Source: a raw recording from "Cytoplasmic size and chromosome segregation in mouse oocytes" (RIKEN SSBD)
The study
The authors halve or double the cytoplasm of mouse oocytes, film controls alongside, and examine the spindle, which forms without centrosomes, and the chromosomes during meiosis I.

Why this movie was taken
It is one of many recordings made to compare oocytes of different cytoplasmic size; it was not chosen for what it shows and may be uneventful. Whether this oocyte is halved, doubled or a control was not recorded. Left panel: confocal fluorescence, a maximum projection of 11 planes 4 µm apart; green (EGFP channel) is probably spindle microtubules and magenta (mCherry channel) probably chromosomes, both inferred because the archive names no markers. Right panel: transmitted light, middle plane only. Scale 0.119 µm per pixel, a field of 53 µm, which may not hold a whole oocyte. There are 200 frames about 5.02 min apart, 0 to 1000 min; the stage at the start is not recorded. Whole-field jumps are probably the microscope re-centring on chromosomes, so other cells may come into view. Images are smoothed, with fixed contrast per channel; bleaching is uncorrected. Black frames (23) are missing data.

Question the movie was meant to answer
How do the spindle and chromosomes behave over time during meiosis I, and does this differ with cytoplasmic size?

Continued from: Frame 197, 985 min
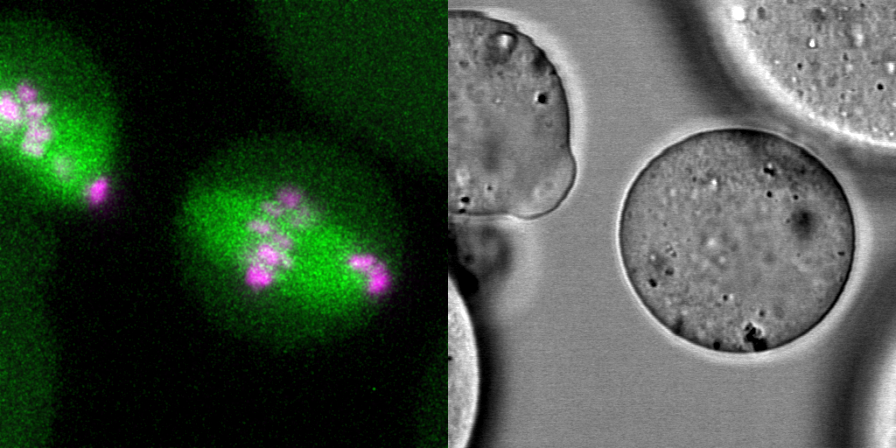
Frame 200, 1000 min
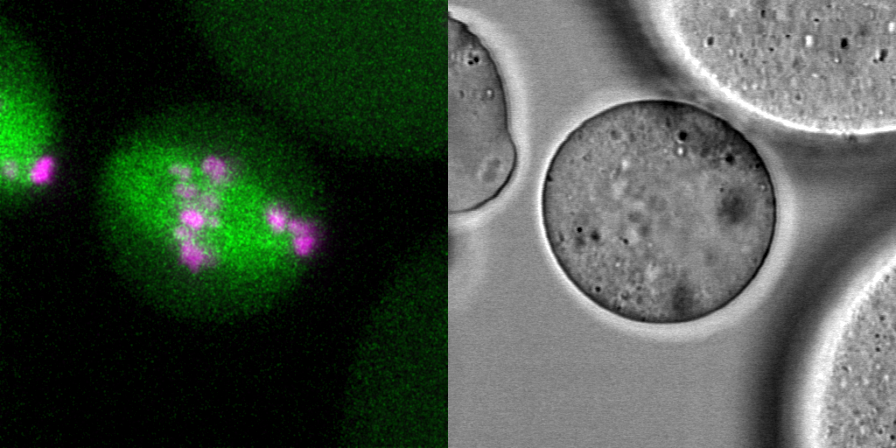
The central small cell ends the recording still unable to align all its chromosomes, nearly 6 h after it first looked bipolar and with no anaphase visible. Its stranded chromosomes now stretch about 4 µm along the spindle, the inner one pointing toward the equator. That body has gained at most about 1 µm on the main group while the outer one stays put, so tilt could explain it as well as a congression attempt. The remaining chromosomes form an uneven, two-row band about 5 µm deep, which resembles a tilted belt more than segregation. If the cell is a first polar body, meiosis II-type arrest could hold it here even without persistent checkpoint signalling from poorly attached chromosomes; neither is tested.

The second small cell's bulge smoothed by 995 min and is indented again at 1000 min, so it fluctuates, by contractility or rolling, without pinching off. The fainter body still lies behind its outlying chromosome.

The oocyte followed originally has not returned, so its anaphase outcome is unknown, and this movie alone cannot establish a size effect.

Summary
A mouse oocyte builds its meiosis I spindle without centrosomes, probably from organising centres and chromatin-driven assembly. Nuclear breakdown fell between 25 and 30 min, and by 126 min chromosomes covered a ball of probable microtubules. Two poles emerged at 146–166 min, and most bivalents had reached a loose belt by 251 min. Streaks along the spindle axis suggested bivalents under tension. The spindle moved from near the oocyte's centre to about 16 µm off centre between 312 and 377 min. The oocyte then held an undivided, uneven band on a turning spindle until at least 804 min, about 13 h after breakdown, before its chromosomes left view.

A small cell beside it had a bipolar spindle by 648 min. Most of its chromosomes stayed central, but one or more remained at a pole to 1000 min. A second small cell repeatedly bulged over an outlying chromosome without visibly dividing. Both are probably first polar bodies of neighbouring oocytes: in a companion recording such bodies build the same spindles with stranded chromosomes after extrusion. Their birth was not filmed here, so this stays an inference.

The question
The movie answers this partly. In the followed oocyte, frames at 126–251 min show spindle assembly, bipolarity and congression, frames at 312–377 min probable outward migration, and frames at 503–804 min a prolonged metaphase-like state. Anaphase, segregation and polar body extrusion were not seen. The spindle's edge came within about 3 µm of the cortex, but stable engagement was not shown.

The movie does not answer the size question. The roughly 55 µm outline, about half the volume of a 70 µm companion oocyte, suggests a halved oocyte, but its treatment is unrecorded. Timing in the recordings compared does not follow size simply: a 51 µm oocyte began anaphase about 9 h after breakdown, while the 70 µm one was still in metaphase after about 16 h. Other work reports faster anaphase in oocytes with excessively large cytoplasm (reviewed in PMC7877541). The small cells, probably in meiosis II, are not a fair size comparison.

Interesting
First, first polar bodies may keep a spindle but align chromosomes poorly. The central small cell is about 25 µm wide and its spindle 23–24 µm long, so crowding might strand chromosomes at the pole; chromatin there roughly doubled in area between 884 and 940 min. Confidence is moderate; tracking polar bodies from extrusion and measuring kinetochore attachment would test it.

Second, the second small cell bulged over its outlying chromosome near 839–849 min and again at 985 min. Chromatin may activate the cortex, or the spindle may push outward. I am fairly sure of the deformation but unsure of its cause; actin imaging, Ran perturbation and microtubule depolymerisation could separate these.

Third, the oocyte's delay may reflect checkpoint signalling, weak APC/C activation or imaging damage. The delay is clear to 804 min, its cause unknown, and a full-sized companion was delayed too, so small volume alone need not explain it. Mad2 and cyclin B1 reporters, Mps1 inhibition and lower-light controls could distinguish them.

